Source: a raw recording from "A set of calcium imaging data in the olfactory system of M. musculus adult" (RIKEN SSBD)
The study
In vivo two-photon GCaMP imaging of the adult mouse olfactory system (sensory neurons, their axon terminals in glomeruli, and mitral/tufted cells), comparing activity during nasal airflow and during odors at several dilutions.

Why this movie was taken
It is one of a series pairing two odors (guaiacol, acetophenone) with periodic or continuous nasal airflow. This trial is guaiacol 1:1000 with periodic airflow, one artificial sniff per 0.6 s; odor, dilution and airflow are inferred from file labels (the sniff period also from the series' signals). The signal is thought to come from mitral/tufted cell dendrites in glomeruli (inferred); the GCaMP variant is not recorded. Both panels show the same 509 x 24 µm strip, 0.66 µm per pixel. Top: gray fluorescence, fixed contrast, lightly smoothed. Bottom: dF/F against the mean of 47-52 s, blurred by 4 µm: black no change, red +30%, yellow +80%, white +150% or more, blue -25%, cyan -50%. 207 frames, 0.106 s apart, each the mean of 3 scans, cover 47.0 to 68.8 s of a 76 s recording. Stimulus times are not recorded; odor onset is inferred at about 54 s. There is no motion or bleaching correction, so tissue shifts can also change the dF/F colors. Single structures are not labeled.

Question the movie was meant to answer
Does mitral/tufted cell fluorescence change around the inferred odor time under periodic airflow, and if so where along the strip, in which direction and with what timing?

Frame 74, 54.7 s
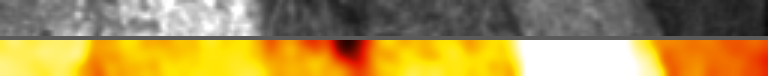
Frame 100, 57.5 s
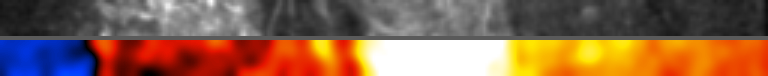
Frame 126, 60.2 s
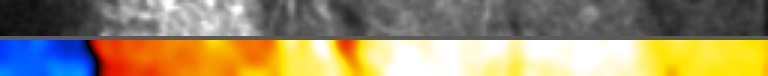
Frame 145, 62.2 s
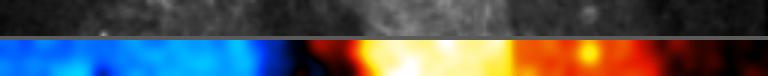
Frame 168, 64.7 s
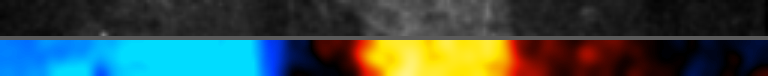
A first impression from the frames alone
The middle compartment changes from a lagging follower of the puff to near-opposition with the field-edge compartment, and stays shifted. Frames: before odor the middle peaked about 0.1 s after the first glomerulus. Late in the movie it peaks near 66.05, 66.6, 67.2, 67.75 and 68.35 s, about 0.15-0.25 s before the field-edge peaks, so it falls as that compartment surges. Its lead may even be widening, though 0.1 s sampling makes that uncertain. Phase is circular: this could be a true advance, a delay of about 0.35-0.45 s, or a puff-locked dip on a plateau. The last would mean the puff now inhibits these tufts. Inference: strong odor drive may have switched the dominant puff effect from excitation to inhibition here.

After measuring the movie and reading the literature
After odor, one patch pulses half a cycle off
After an odor ends, one patch of mouse smell-circuit nerve fibers pulses about half a sniff cycle out of step with its earlier rhythm in four of four pulsed-airflow recordings of one field, but whether each sniff suppresses it or excites it late is not settled.

One compartment about 94 µm wide, presumed mitral/tufted dendrites, pulses about half a sniff cycle out of step with its earlier rhythm once odor ends. This holds in 4 of 4 periodic-airflow trials, two guaiacol and two acetophenone, and no consistent oscillation remains in 2 of 2 continuous-airflow trials. All six appear to show one field, so it is one compartment in one animal.

In the main movie its signal peaks 0.09 s after the bright left compartment before odor. During odor the lag grows as modulation fades on a plateau. From about 61.2 s it sits 0.21-0.25 s ahead, equal to 0.35-0.39 s behind, in all 12 measured cycles. The first reader's late timing is right. But the change does not begin at frame 74, the lead does not widen, and the field edge is still silent when it starts.

Could processing have made it? The middle is unclipped, synthetic waves on the real plateau are recovered at the right lag, motion is excluded, and detector crosstalk fails because the dip persists when the bright compartment is nearly quiet. Averaging three scans limits waveform detail, so it blurs the sign question but does not create a half-cycle shift. The movie ends at 68.8 s, so recovery is unseen.

The proposed switch from excitation to inhibition is not established. The baseline follower signal is mostly diffuse, with little step at the right border. The firmer contrast is in the two acetophenone trials, where odor pulses drive the compartment at about +0.09 s and clean air afterwards moves it oppositely. Fitted directly, inversion beats delay in 3 of 4 trials with one template, clearly in only one; the main movie leans slightly to delay; the compartment's own template is neutral. The same test is decisive elsewhere: columns 285-340 show a genuine delayed, fast-rising response after acetophenone. Decay against continuous flow disagrees between odors. After guaiacol the right compartment also advances by 0.15-0.22 s, so phase change is not unique to the middle. I put puff-locked inhibition at about 50%, delay at about 35%.

The record says nothing on phase. The probable source, Iwata and colleagues 2017, could not be opened and may show it. The nearest opened work reports inverted glomerular responses after odor; inhalation-linked hyperpolarization and respiration-driven phase tuning are also known. What remains is a specific post-odor case. Omitting single puffs on the plateau, with the airflow trace and unaveraged scans, would decide: a missing dip means inhibition, a missing later peak means delay.

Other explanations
1. Delayed excitation, about +0.36 s (about 35%). For: columns 285-340 after acetophenone oscillate at +0.27 s and fit a delayed excitation decisively in 2 of 2 trials (residual ratio 0.22, 0.10), and their late rise occurs only with periodic airflow (F 71-75 vs 29). Against: the middle itself does not fit that kernel decisively in any of 4 trials, although edge, right, G1 and columns 285-340 do in every test (0.04-0.33).
2. Rebound or mixed excited and suppressed dendrites in one compartment (about 10%). For: gradual lag growth as excitation fades in 2 of 2 guaiacol trials. A graded change is also suggested by the right compartment's 0.15-0.22 s advance after guaiacol.
3. Qualifier, about 50%, compatible with all above: the baseline follower was not this compartment's own signal. For: diffuse baseline step and lag shared with the right compartment. Against: a small texture-locked part, 2.7±0.3 in main and 1.1-1.4 elsewhere, though scaled diffuse fluorescence could give it.
4. Tissue motion or focus (under 3%): the ratio map is positive in 100% of middle pixels in 4 of 4, change scales with brightness (r 0.86-0.91), no gradient dependence, registered shift 0.08-0.14 px.
5. Detector undershoot or out-of-focus light (under 3%): present at 63-65 s in main with G1 amplitude 2.3, absent at baseline with G1 amplitude 38-46.
6. Clock drift, aliasing, averaging or a draining plateau (under 2%): edge and G1 return to -0.01 s; synthetic lags are recovered.

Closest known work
Nearest opened: PMC13066794 (in part): mouse bulb glomerular responses after odor offset are inverted relative to odor responses and persist. Same: post-odor inversion, mouse bulb dendrites. Differs: population ON/OFF vectors; passages read describe no sniff-cycle phase within one glomerulus. Left as new: a half-cycle reversal of the clean-air response of one compartment after odor, sign unsettled.
- PMC7378796 (in part): inhalation-linked hyperpolarization in putative tufted cells during odor, phase advance in mitral cells. Differs: single cells during odor, not clean-air puffs afterwards.
- PMC5179112 (in part): respiration-driven inhibition tunes phase; its model attributes sensory-evoked phase shifts mainly to intraglomerular inhibition. Differs: optogenetic input, spikes, no post-odor test in passages read.
- PMC3610170 (in part): sniff-triggered glomerular M/T calcium responses with habituation. No inversion in passages read.
- PMC3027679 (in part): nasal flow reshapes rat bulbar response; no reversal found.
- PMC4672005 (in part): temporal profiles change with adaptation; nothing on clean-air phase in passages read.
- Iwata 2017: probable source, not opened.

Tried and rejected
- Motion: ratio maps, registration (1-px control detected as a 0.5-0.76 px change), gradient correlation; rejected.
- Plateau or detrending artefact: rejected by synthetic lags.
- Edge-driven lateral inhibition as the needed driver: rejected by timing.
- Sign versus delay by waveform fit: undecided in the middle although the method decides in other compartments.
- Plateau decay as proof of net suppression: inconsistent between odors.
- Widening lead: rejected.
- My earlier statement that neighboring compartments follow the air normally: narrowed; edge and G1 do, right does not after guaiacol.

